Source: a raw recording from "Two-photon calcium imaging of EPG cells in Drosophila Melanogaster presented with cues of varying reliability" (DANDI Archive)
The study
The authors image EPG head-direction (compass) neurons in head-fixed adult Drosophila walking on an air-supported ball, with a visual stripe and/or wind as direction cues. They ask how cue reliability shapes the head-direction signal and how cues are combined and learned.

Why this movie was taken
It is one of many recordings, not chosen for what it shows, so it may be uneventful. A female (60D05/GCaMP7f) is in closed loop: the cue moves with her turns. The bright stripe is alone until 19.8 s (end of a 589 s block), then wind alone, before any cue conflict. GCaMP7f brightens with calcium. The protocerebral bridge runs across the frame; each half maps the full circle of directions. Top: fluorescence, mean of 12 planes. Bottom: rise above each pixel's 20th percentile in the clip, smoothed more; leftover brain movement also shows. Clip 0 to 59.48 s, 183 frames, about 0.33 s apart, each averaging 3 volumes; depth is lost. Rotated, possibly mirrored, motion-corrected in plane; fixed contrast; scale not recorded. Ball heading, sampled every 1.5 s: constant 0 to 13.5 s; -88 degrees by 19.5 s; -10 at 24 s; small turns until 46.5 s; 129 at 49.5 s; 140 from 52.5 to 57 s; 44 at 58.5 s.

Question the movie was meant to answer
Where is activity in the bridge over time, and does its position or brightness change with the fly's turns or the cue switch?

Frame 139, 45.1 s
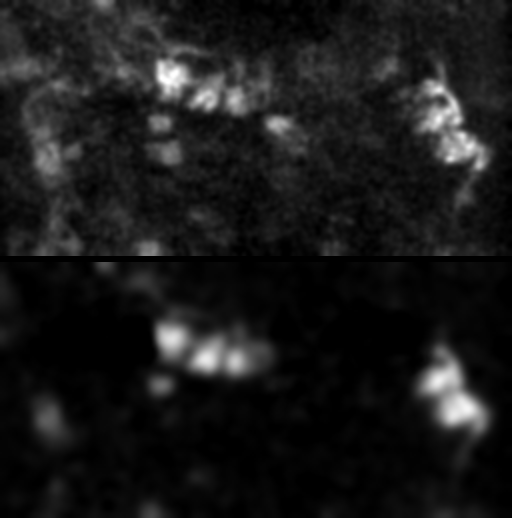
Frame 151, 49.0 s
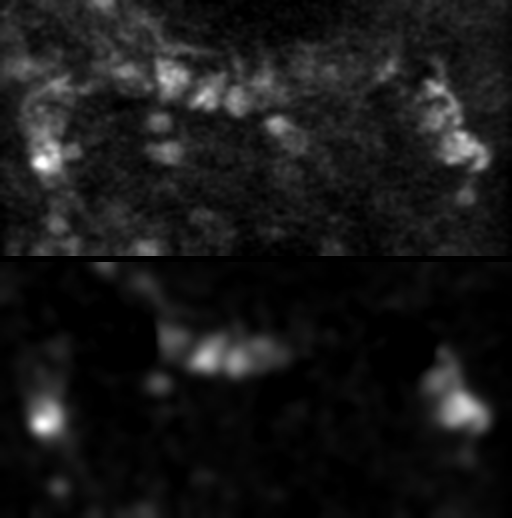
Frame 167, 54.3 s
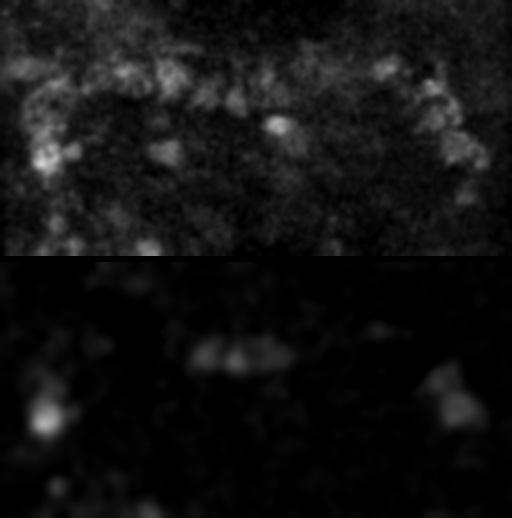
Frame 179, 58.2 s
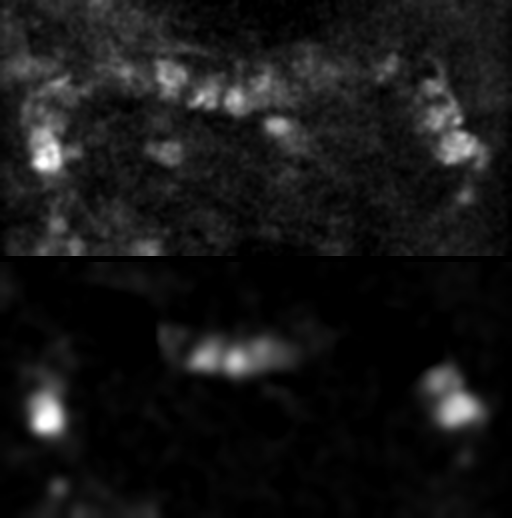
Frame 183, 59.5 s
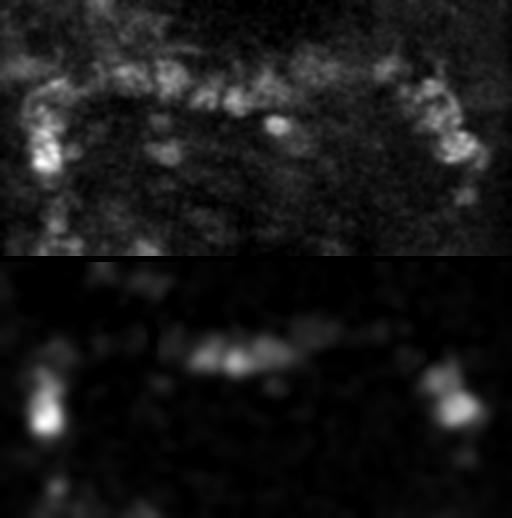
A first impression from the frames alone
Bump fails to follow two large ball rotations under wind, although it followed earlier turns under the same cue. Seen: the ball goes from 3 to about 139 degrees (46.5 to 51 s) and from 140 to 44 degrees (57 to 58.5 s). The bump shifts by less than one glomerulus each time, and its first small lean is opposite to the expected direction. The turns near 24 and 33 to 34.5 s did move it by about the expected amount. Established: PEN input normally shifts the EPG bump with turns. Inference: wind pinning is awkward, because in closed loop the wind should rotate with the ball and push the bump the same way. That leaves weak PEN drive, wind that did not rotate as intended, or ball rotation that was not fly turning (slip, grooming, tracking error).

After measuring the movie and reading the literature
Fly compass barely moved during two big turns
In one fly with wind as its only direction cue, the compass activity moved by only about one bridge segment, the wrong way, while the ball under the fly rotated by about 136 degrees, and did not move in a later 96-degree rotation; 4 of 19 readable large turns in three other flies were missed too, so this looks like ordinary loose tracking.

Two things cannot be tested here: whether the fly really turned, and whether the wind really rotated. The clip has no walking speed, video, full-rate yaw or nozzle position.

What is seen is clear. Activity in fly 54 forms two peaks, one in each half of the bridge, that move together. Late in the clip, with wind as the only cue, both named ball rotations were missed. In the first, about 136 degrees, the peaks should have moved three glomeruli. They moved about one or less, the wrong way: +11 to +56 degrees in all 81 decoder variants. The later profile matches a shift of +51 degrees (r 0.79) and not the expected one (r -0.80). In the second, 96 degrees, calcium rose but position did not change; the clip ends a second later. Residual in-plane motion, saturation and repeated frames do not explain this. Averaging the planes could hide a depth change, but hardly a three-glomerulus move in both halves.

The contrast with earlier turns is weaker than claimed. The turn before 24 s pulled the bump for about a second, then it rebounded past its start. The turn at 33 s was followed weakly. Over 24.5 to 39 s the bump drifted more than 100 degrees with almost no net turning. So tracking was loose from soon after the cue switch, and did not fail suddenly. The clip covers only the first 40 s of the wind block.

Misses are not special to this fly. In three of the five other movies, 4 of 19 readable large turns were missed, 12 were followed and 3 fitted neither; the other two movies had no readable turn. The closest match, fly 59, was under the bright stripe: a 137-degree turn with a wrong-way shift of 37 degrees, though only half its bridge could be read. That case speaks against wind as the general cause. The same method followed fly 48's stripe turns, 497 degrees of bump for 583 of turning.

My reading, which is inference, is ordinary loose tracking, with wind probably not anchoring the bump in this fly. The main rival is ball movement without an intended turn, since both misses border a pause.

The nearest paper I opened is the source paper. It reports that accuracy differs strongly between individuals and cues, and that without airflow the bump drifts as in darkness. Other work reports drift and larger offset shifts. Only the description of these single events is new, so I score it low.

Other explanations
1. Ball rotation without intended turning (leg drag, grooming, slip, tracking error), about 22%. For: both misses border a 6 s stop. Against, weakly: calcium rises at 57.5-58.5 s as the ball moves, as with locomotion. Needs fly video, walking speed and full-rate yaw; cannot be run.
2. Wind nozzle or airflow not rotating as intended, about 8%. Stationary wind would tend to hold the bump, but would not explain the earlier drift and rebound. Needs nozzle position; cannot be run.
3. Imaging, projection or decoding artefact, about 3%. All 81 decoder variants, both halves and the template lag agree that the expected shift is absent. The mean of 12 planes and in-plane-only correction could hide a depth change, which may alter glomerulus brightness and the exact size of the small shift, but is unlikely to hide a three-glomerulus move in both halves. Averaging 3 volumes could hide only excursions shorter than about 0.3 s.
4. A new bump-to-world mapping after the cue switch, about 2%. After turn 1 the offset happens to return near its stripe-period value, then leaves it at 58.5 s.

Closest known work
Nearest: PMC12321575 (opened), the same data set: between-fly variation in tracking accuracy and cue preference, and drift without air flow; differs in giving block summaries, not single missed turns. PMC5440168 (opened): EPG bump follows turns in darkness with some drift and larger low-frequency shifts; its model bump saturates at high angular velocity and sticks for small slow turns, neither fitting about 30 to 55 degrees/s well. PMC12724720 (opened, preprint): bump-ball offset highly variable in darkness; tracking poor even with a visual cue when octopamine synthesis is disrupted. PMC10881393 (opened): EPG phase normally follows virtual rotations, the contrasting case. PMC9729112 (not opened, abstract only): dopamine and plasticity during orienting movements. Left as new: only the description of these single events.

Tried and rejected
Hidden shift of two to three glomeruli: rejected. In-plane motion artefact: rejected. Inferring fly movement from residual brain jitter: no window stood out, so uninformative. Overlapping 3 s miss counts (fly 54 wind 5 of 5) were replaced by non-overlapping turns (2 of 3 readable). Fly 48's second wind turn (+95, bump -8) looks like a miss but falls below the vector-strength cut (0.33), so it is not counted. Unwrapped traces of flies 57 and 50 in a check contain wrapping jumps; wrapped phases were used. Several turns in other flies fit neither class, including fly 57 under wind (turn -80, bump +97, the wrong way). The miss and follow thresholds (one third of the turn; within 45 degrees) are my choice.

